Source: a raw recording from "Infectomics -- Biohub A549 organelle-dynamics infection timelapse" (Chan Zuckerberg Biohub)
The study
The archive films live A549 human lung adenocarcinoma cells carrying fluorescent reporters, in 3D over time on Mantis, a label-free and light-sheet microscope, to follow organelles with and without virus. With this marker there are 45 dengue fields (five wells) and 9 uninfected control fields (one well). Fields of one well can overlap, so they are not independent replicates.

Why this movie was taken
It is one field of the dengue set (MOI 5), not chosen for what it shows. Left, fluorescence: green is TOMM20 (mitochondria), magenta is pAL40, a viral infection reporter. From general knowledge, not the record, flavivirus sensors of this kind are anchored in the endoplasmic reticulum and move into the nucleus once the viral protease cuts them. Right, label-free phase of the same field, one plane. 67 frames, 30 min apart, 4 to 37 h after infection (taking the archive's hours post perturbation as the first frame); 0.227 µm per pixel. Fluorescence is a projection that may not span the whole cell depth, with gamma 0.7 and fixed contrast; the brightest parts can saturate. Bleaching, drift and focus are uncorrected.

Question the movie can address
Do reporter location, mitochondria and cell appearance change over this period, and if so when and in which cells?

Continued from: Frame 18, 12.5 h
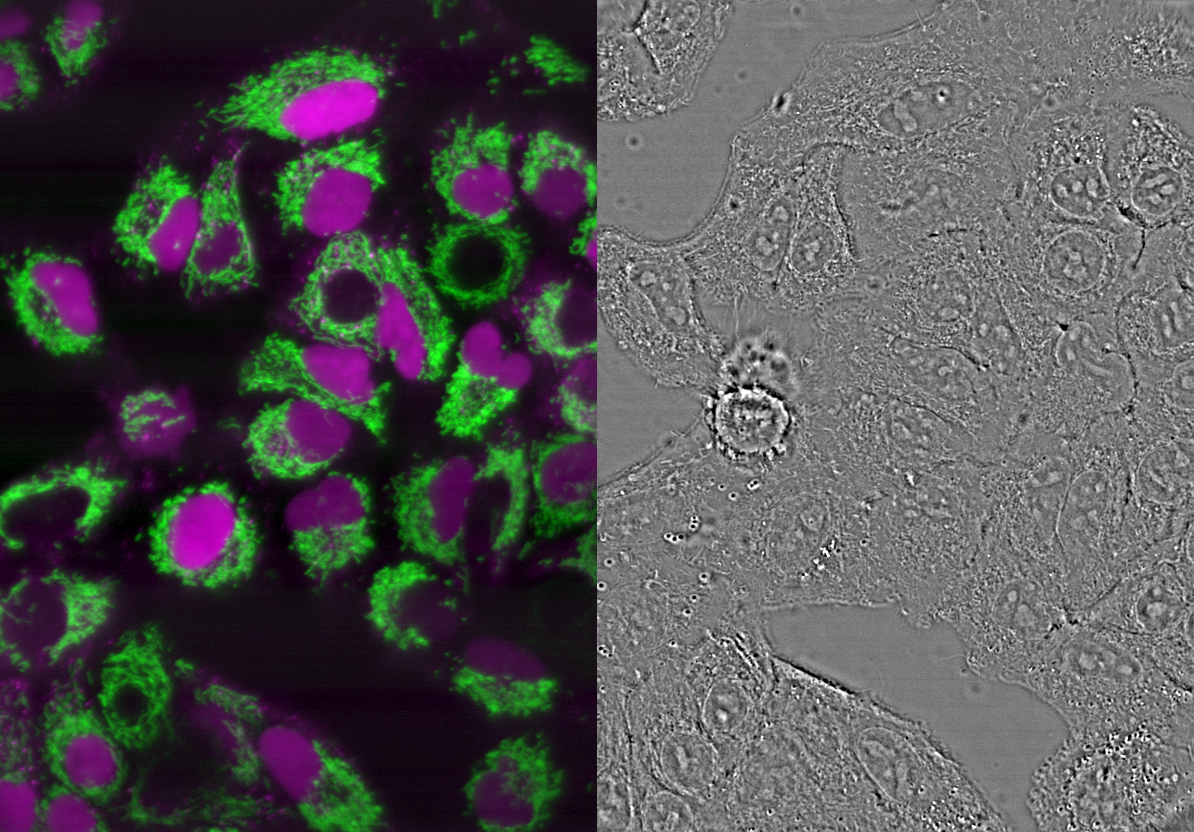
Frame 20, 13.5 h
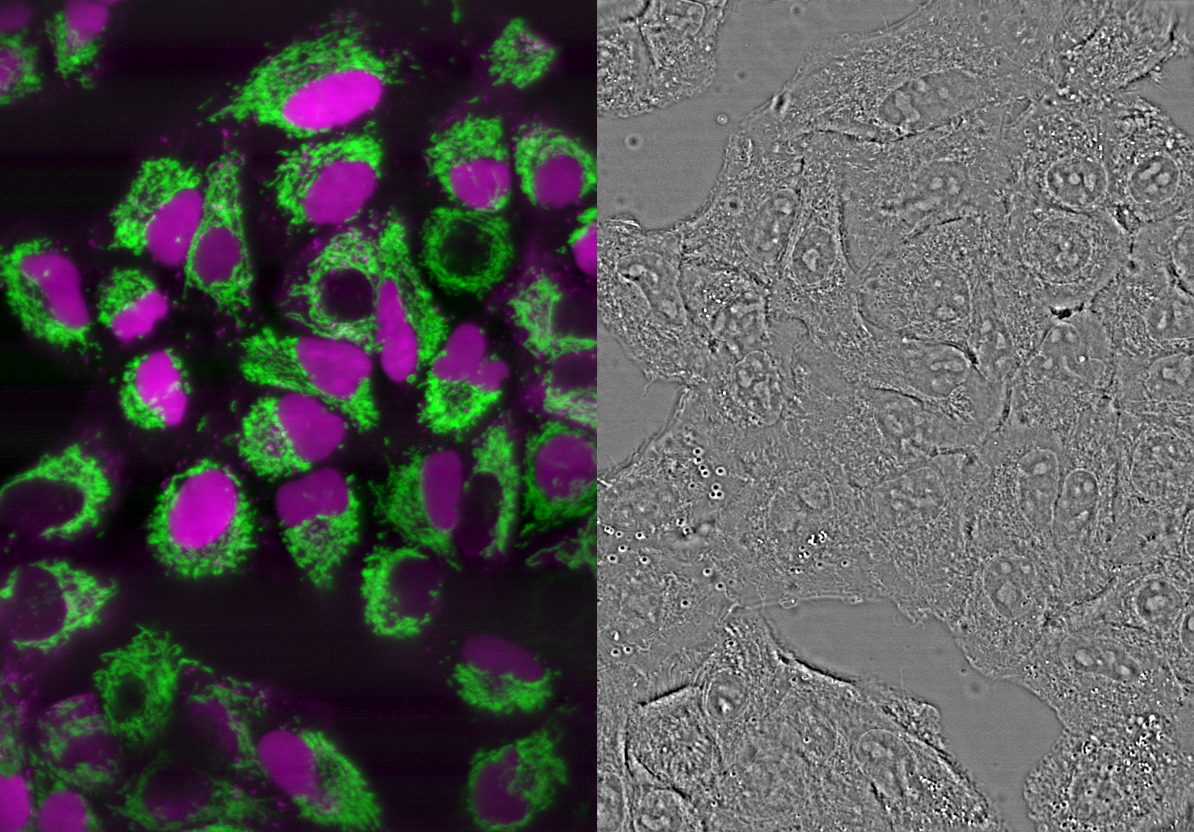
The upper sister was dividing, not dying. By 13.0 h it has produced two compact daughters, each with bright nuclear pAL40, so the blurred mass at 12.5 h was probably the other daughter lying above the imaged plane. By 13.5 h both are flat and their nuclei have enlarged. The upper daughter's mitochondria face away from its sister, while some of the lower one's cross its nucleus. The parent's large soluble pAL40 pool was evidently inherited and re-imported within about 30 minutes, so the daughters' brightness need not reflect new cleavage.

At the lower edge, a cell whose nucleus was still filled at 13.0 h has, by 13.5 h, drawn in its borders; its pAL40 has spread and its mitochondria have become fuzzy and broken up. This is probably mitotic entry with envelope breakdown, although early retraction before death could look similar.

The undivided sister and upper-edge cell stay bright, with networked mitochondria and no cytopathic change. The reporter-negative nucleus remains dark.

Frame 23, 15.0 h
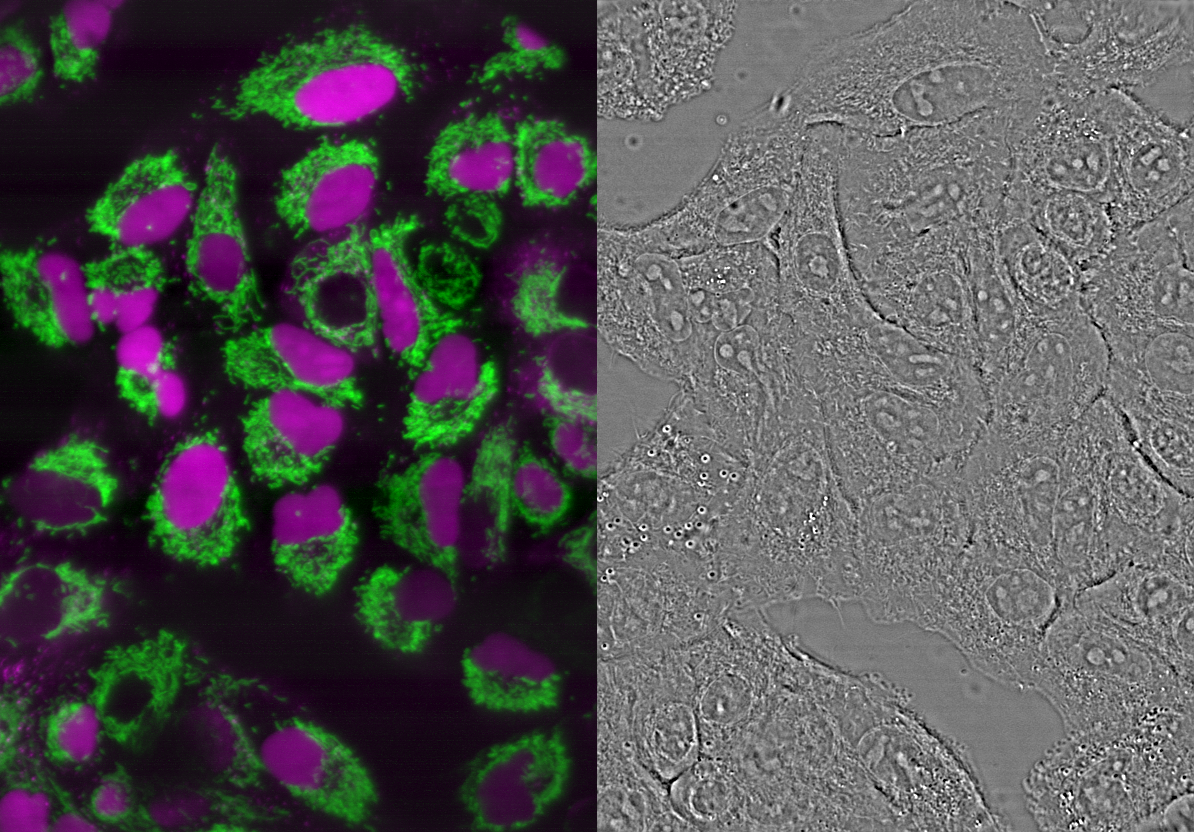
The cell lacking pAL40 also divides. By 14.0 h it has rounded with dispersed mitochondria, by 14.5 h it has split, and by 15.0 h both daughters have begun to flatten with rings of mitochondria around still-dark nuclei. Having almost no reporter, it cannot show whether mitosis releases pAL40 from the ER, but it confirms that the nuclear signal elsewhere is not background. The better test is in uninfected fields, where reporter-bearing cells divide and almost no nuclei fill, so division alone does not explain the filling here.

The retracting lower-edge cell was dividing, not dying: two small daughters now have filled nuclei. A right-edge cell also rounds by 14.0 h, loses its nuclear filling and leaves daughters that regain it by 15.0 h.

The upper sister's two daughters rebuild abnormal nuclei. After 13.5 h, one becomes several lobes and the other two near-separate bodies meeting at a pAL40- and TOMM20-rich focus. Missegregation after a disturbed mitosis, or cytoskeletal indentation near the centrosome, could explain this. Their retained reporter and mitochondria argue against apoptotic fragmentation, and dengue need not be the cause.

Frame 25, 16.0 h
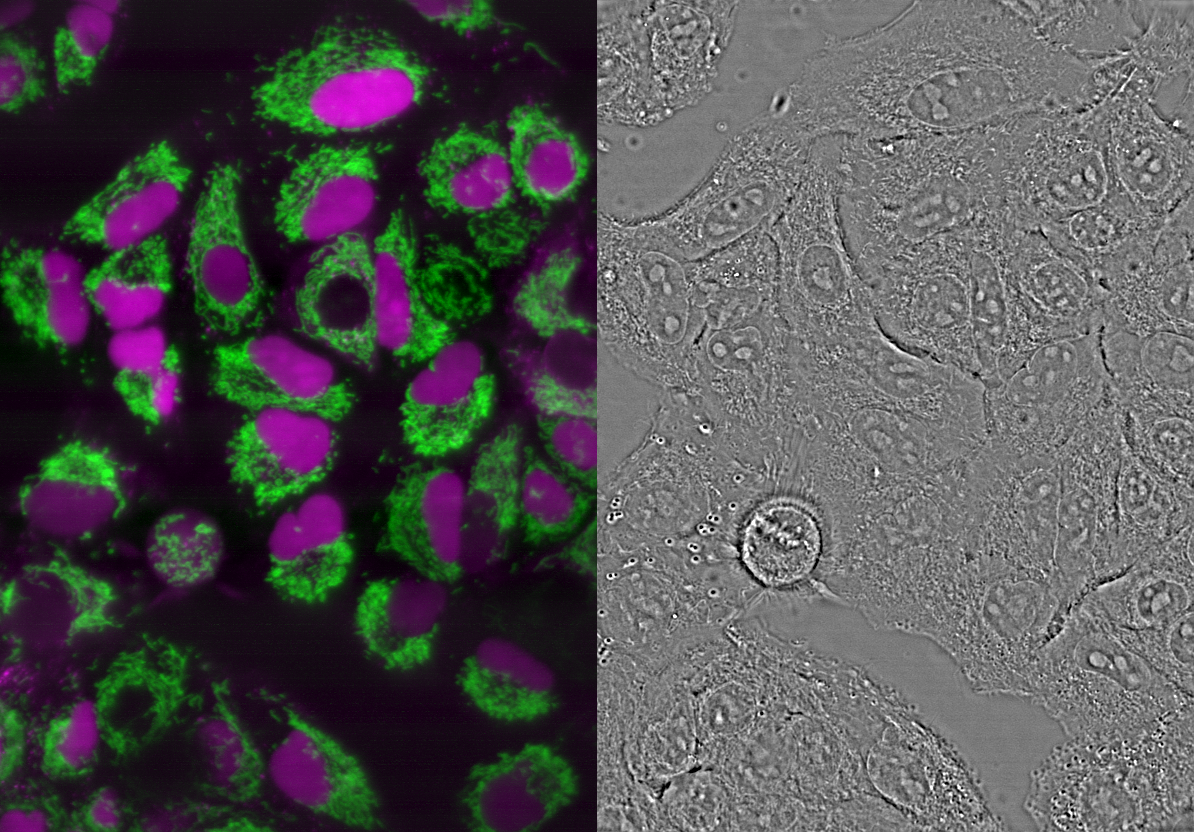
The remaining bright sister now enters mitosis, so many hours of strong nuclear pAL40 have not stopped its cell cycle. It is flat with a filled nucleus at 15.5 h. By 16.0 h it is a sphere tethered by retraction fibres, its mitochondria are scattered as short pieces, and its pAL40 is spread through the cell at much lower intensity. Phase shows a granular band across its middle, probably chromosomes gathering toward metaphase. The dimming fits nuclear reporter diluting into the cytoplasm after envelope breakdown, with rounding out of the imaged depth perhaps adding to it.

The upper sister's two daughters keep their reporter. One daughter's lobes have drawn into a single notched mass, which favours indentation or delayed reshaping over fragmentation there, while the other's nucleus still looks divided.

The reporter-negative daughters flatten further with dark nuclei, as expected without reporter. Elsewhere nuclear filling is nearing its ceiling: about 25 nuclei are clearly filled, against at most one in uninfected fields, so NS2B-NS3 is probably active in most cells. Interphase mitochondria stay networked and no cell looks clearly cytopathic, so this protease activity runs for hours before visible damage.

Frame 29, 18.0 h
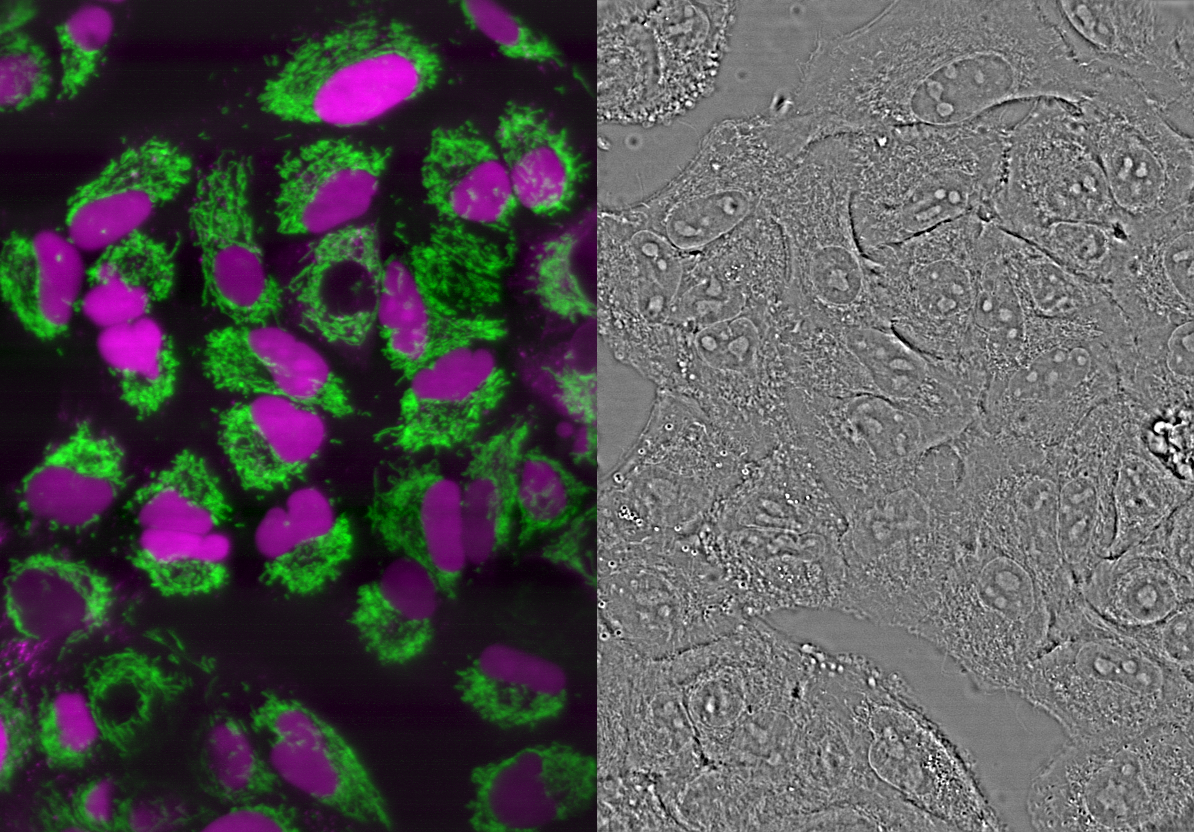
The remaining bright sister completes division, confirming that its round, dim state was mitosis. By 16.5 h two compact daughters already hold concentrated pAL40 in small nuclei among mitochondrial fragments. By 17.0 h they have flattened, their nuclei have enlarged, and their mitochondria lie mainly away from each other. The reporter pool was thus re-concentrated quickly after the nuclear envelope reformed, without requiring new NS2B-NS3 cleavage. By 18.0 h the nuclei still press together and the lower one is lobed, perhaps from crowding or incomplete reshaping.

The upper sister's daughters are rounding out their nuclei too. The separate-looking body beside one daughter's nucleus draws in until a single notched mass remains, so deep lobing now looks likelier than missegregation.

The undivided upper-edge cell stays bright, while the ring-network nucleus stays dark beside bright neighbours. Mitochondria remain networked in these cells. A coarse, blebby body appears at the right edge at 18.0 h; it could be a dying cell, a mitotic cell or drifting debris, and cannot yet be tied to dengue.

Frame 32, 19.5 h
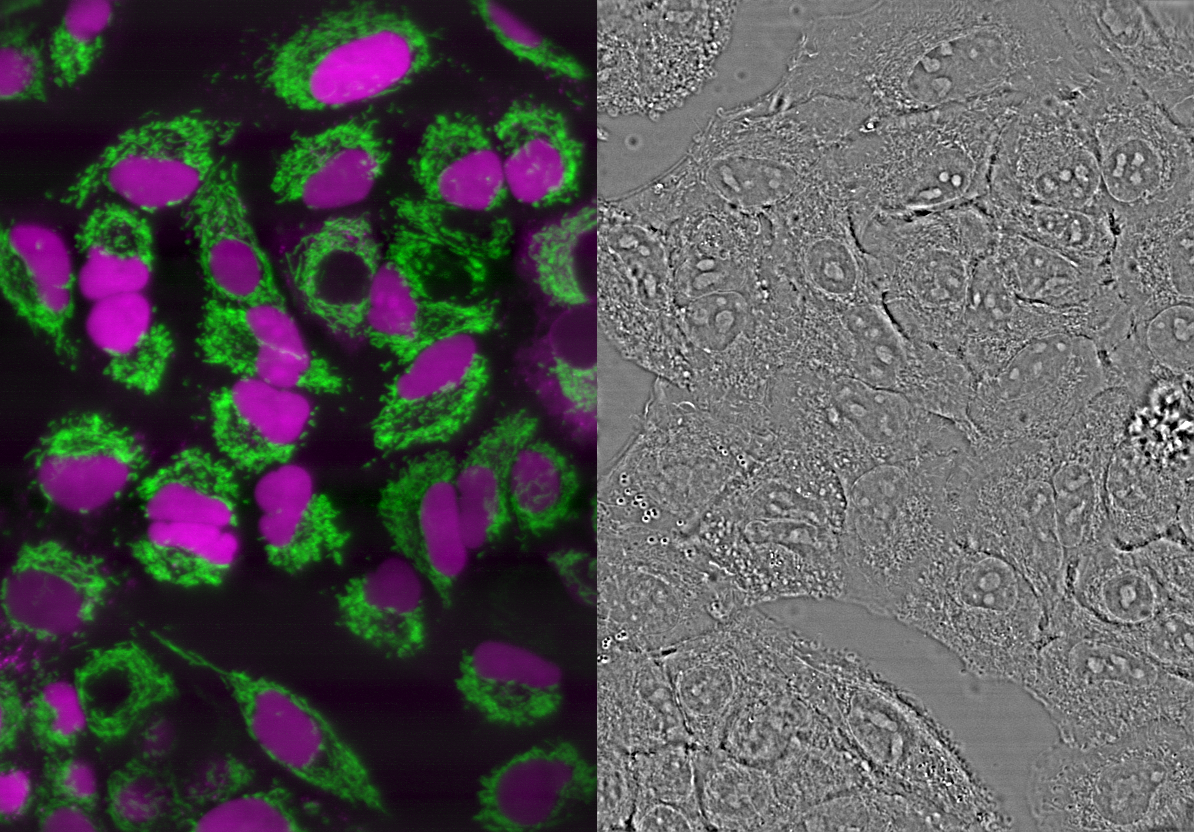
Most cells hold their earlier state, while one more divides in the lower island. Beside the spindle-shaped cell, a dim nucleus still holds pAL40 at 18.0 h. By 18.5 h that filling has dispersed, at 19.0 h a rough, rounded body stands there in phase, and by 19.5 h flat cells with modest nuclear pAL40 occupy the site. They are probably its daughters, already re-importing reporter. The spindle-shaped cell extends a thin process into the area, and mitochondria fill it, probably carried along microtubules.

The closely apposed daughter nuclei keep strong pAL40, and the upper pair becomes rounder, favouring slow nuclear reshaping. In a central cell, a mitochondrial strand lies along a deepening nuclear crease, so indentation can occur without division.

The blebby body at the right edge persists and moves inward without matching TOMM20 or pAL40. Mitosis is now less likely than a dead cell or debris lying on the layer. The ring-network and reporter-negative nuclei stay dark, while about 27 others stay filled. Interphase mitochondria remain networked, as in uninfected fields, so whatever the viral protease is doing, it has not reshaped mitochondria in an obvious way.

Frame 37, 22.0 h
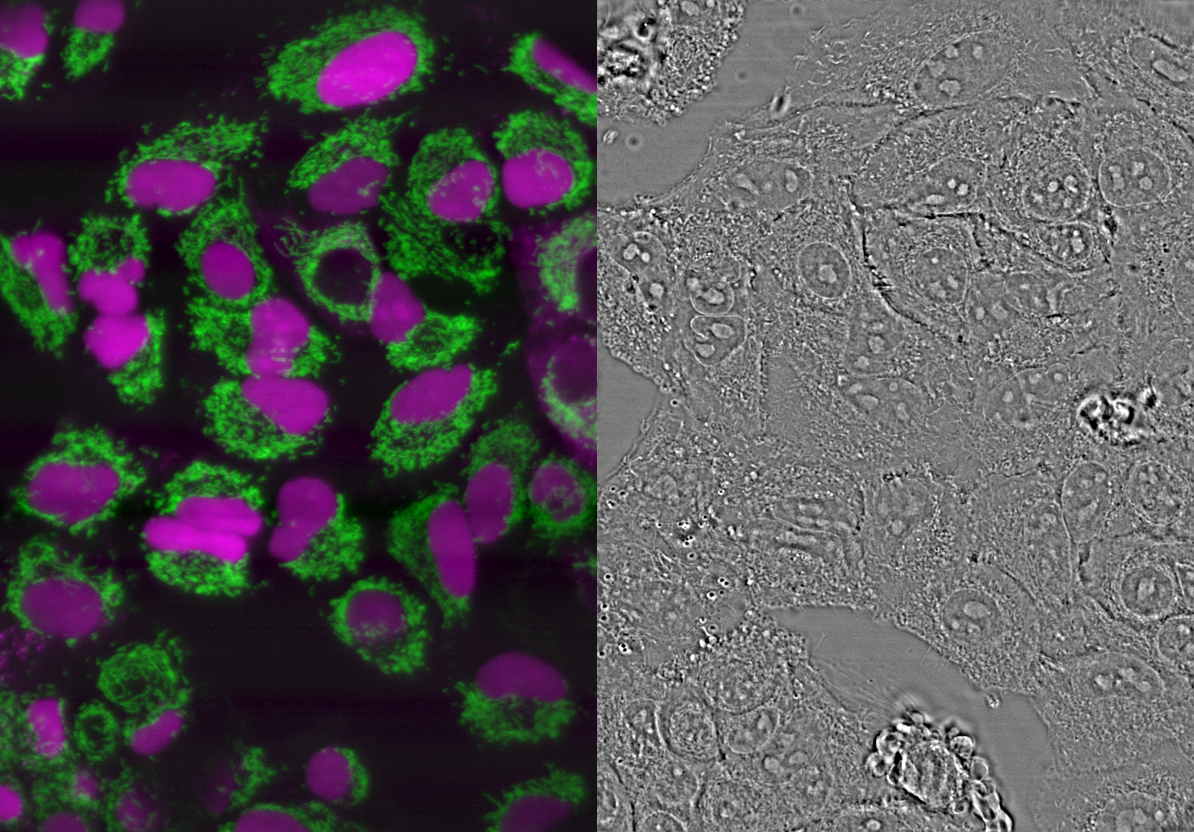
The spindle-shaped cell in the lower island loses adhesion and collapses, the first strong candidate here for cell death. It withdraws its mitochondria-filled process by 20.5 h, then shortens steadily while its edges gain contrast. By 22.0 h it is a rough, blebby body beside the gap. Earlier mitotic cells rounded within about 30 minutes and lost nuclear pAL40. This cell takes about two hours, and its pAL40 stays confined to a small, round nucleus with a thin crescent of mitochondria. Actomyosin-driven apoptotic shrinkage is therefore likelier than division, but a delayed mitosis is possible. Its nucleus was moderately filled, and no such collapse was seen in uninfected fields at this stage, so infection may contribute, but one cell cannot show that.

Nearby, a cell with a dark nucleus and almost no reporter rounds at 21.0 h, and by 22.0 h two pAL40-free mitochondrial rings occupy its place, probably its daughters. Without reporter they cannot test whether mitosis releases pAL40.

The upper apposed nuclei become lobed again, so their earlier rounding was not a lasting recovery. The upper-edge cell stays bright, and mitochondria in flat cells remain networked.

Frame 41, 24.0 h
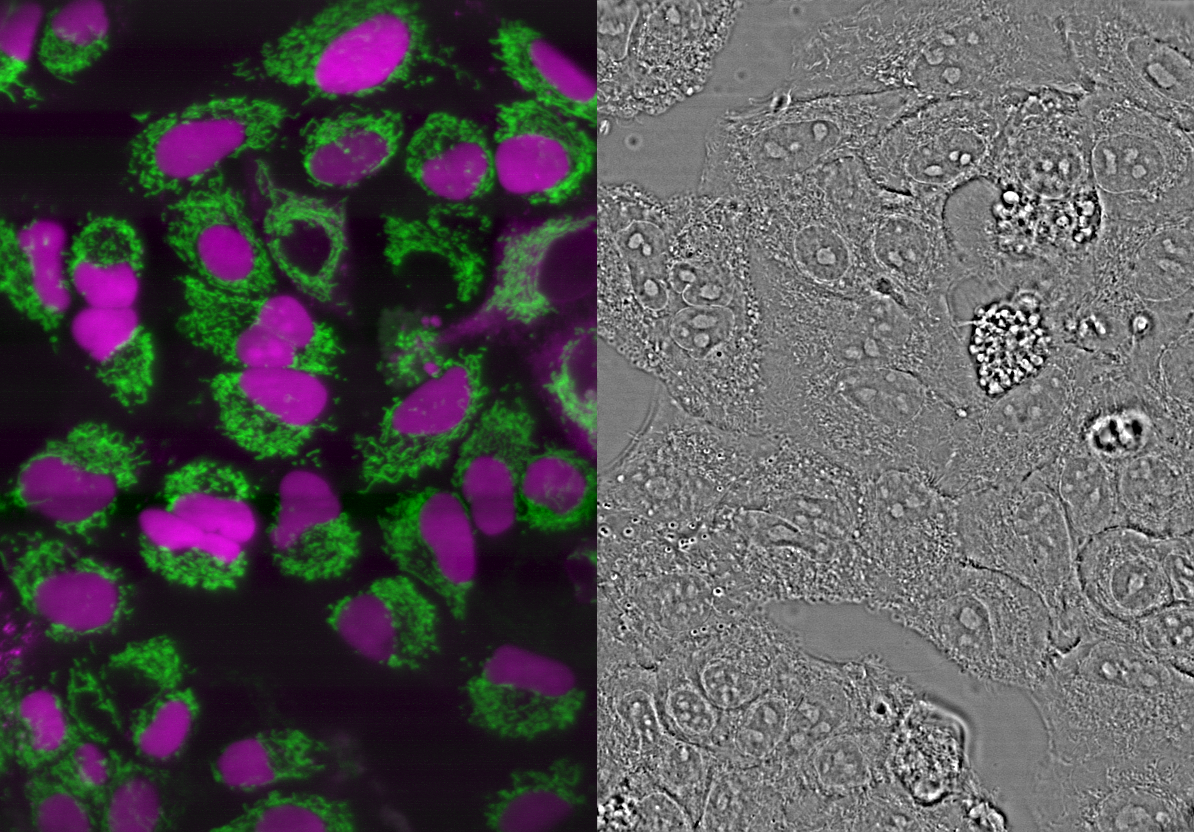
Cell death is now visible in this layer. The collapsing spindle-shaped cell loses its compact nuclear pAL40 by 22.5 h, leaving scattered reporter and TOMM20 fragments that fade while its body stays rough. It yields no evident daughters, so delayed mitosis now looks unlikely.

A second cell, below the ring-network cell, collapses faster. Its pAL40-filled nucleus is distorted at 23.0 h. By 23.5 h that filling is gone and the body is covered in blebs, and by 24.0 h only small pAL40 bodies and dim, broken mitochondria remain. This fits apoptosis, with caspase-driven contraction and nuclear breakup, and reporter leaking out, though lifting from the imaged depth may add to the loss.

Just above, a nearly pAL40-free cell, probably one of the reporter-negative daughters, is flat with a small TOMM20 ring at 23.5 h. By 24.0 h blebs cover its site and the ring is gone, so it is probably the third to die. Its dark-nucleus neighbour beside the new gap keeps its mitochondria, now drawn into an arch. The first two cells had filled nuclei, the third could not report infection, and the brightest cells survive, so death has no simple relation to pAL40. Dengue, bystander stress and light damage all remain possible, but no such collapse was seen in uninfected fields imaged on the same schedule, so light alone is unlikely.

At the right, a cell with cytoplasmic pAL40 and a dark nucleus extends a process toward the vacated area.

